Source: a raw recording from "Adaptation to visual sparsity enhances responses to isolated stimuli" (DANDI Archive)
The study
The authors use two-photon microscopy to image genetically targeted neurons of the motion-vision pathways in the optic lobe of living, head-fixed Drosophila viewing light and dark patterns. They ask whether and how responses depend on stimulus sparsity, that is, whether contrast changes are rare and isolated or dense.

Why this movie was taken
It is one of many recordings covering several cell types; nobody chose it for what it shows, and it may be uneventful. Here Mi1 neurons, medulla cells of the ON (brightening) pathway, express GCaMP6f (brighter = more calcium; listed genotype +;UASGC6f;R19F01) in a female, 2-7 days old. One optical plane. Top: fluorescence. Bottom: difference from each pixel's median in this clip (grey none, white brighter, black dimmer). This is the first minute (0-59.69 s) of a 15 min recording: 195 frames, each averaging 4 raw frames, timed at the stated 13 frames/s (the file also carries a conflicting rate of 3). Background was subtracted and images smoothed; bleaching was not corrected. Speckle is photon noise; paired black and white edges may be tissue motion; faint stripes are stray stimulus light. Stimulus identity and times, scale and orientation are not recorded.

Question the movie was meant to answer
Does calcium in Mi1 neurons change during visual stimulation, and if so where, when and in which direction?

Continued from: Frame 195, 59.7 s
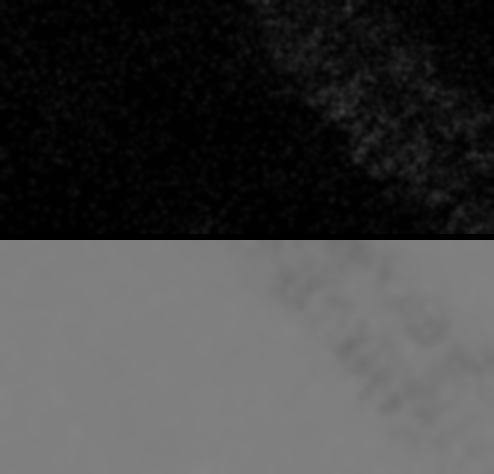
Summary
Mi1 neurons tile the medulla, one per visual column. In other work, brightening hyperpolarizes L1, its inhibitory glutamate release falls, and Mi1 takes up calcium and passes the ON signal to T4; GluClα and the GABA receptor Rdl both contribute [PMC6845231]. Here, GCaMP6f signal repeatedly rose in arbors on both sides of the neuropil band and fell back to a low floor. Seven map-wide surges came about 2 s apart (4.6, 6.6, 8.6, 10.8, 12.6, 14.8 and 16.8 s), each about a second long. Later responses started in one part of the map or moved along it: from one end at 23.7, 35.7 and 53.2 s, with second waves running the same way (26.8-28.0, 56.6-57.8 s) or back the other way (38.8-40.0 s; a travelling gap at 46.2-47.1 s). Limited blocks were active at 29.2, 41.5 and 47.4-48.6 s. The map was quiet at 19-23, 31-34, 44-45.5 and 50-53 s, and at the end. Flashes and then moving or local brightening, relayed partly through L1, probably drove these patterns.

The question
The movie answers largely. Mi1 calcium clearly rises in arbors of both layers, across the map (14.8 s), in blocks with sharp borders (27.4 s) or with gaps (46.2 s), then returns to a floor; below-median signal need not mean suppression below rest. The link to vision is strong for the seven surges: stray light steps up before each rise, by up to about 0.3 s, and calcium often starts falling while the light is still on (4.9, 8.9, 15.1 s). In other work Mi1 also gives a transient then a plateau to full-field flashes [PMC13211874]. A Tm3 recording from another fly surges at the same seven times, as expected from a shared stimulus rather than either fly's state. For the later fronts, stray light changes only gradually and the pattern is inferred. Without stimulus times, sparsity cannot be tested. The 2 s rhythm and a calcium decay near 0.35 s suit 13 frames/s better, but the conflicting rate could make all durations over four times longer.

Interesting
1. Thin neurites leave one edge of the band during strong responses (14.8, 27.4, 46.2 s), with faint patches beyond them. They are probably cell body fibres and somata. The patches brighten in sequence, in the same direction as the arbor wave each time (27, 40, 46.5, 57 s), so activity explains them better than focus shifts. Single-cell labelling with a calcium-insensitive red marker would test this.

2. Borders between active and quiet columns are sharp and cross both layers (27.4, 41.5, 47.4-48.6 s). Surround inhibition may sharpen an already sharp edge in the scene; confidence is low. Comparing bars of different widths, with and without blocking candidate inhibitory inputs such as C2, would separate these.

3. After three long lows, columns at one end responded first (23.7, 35.7, 53.2 s). A moving edge is likeliest: columns started almost together during the surges, and the order reversed at 38.8-40.0 s, so fixed delays do not fit. Edges moving in known directions after dark periods of varied length would confirm this and test recovery from adaptation.

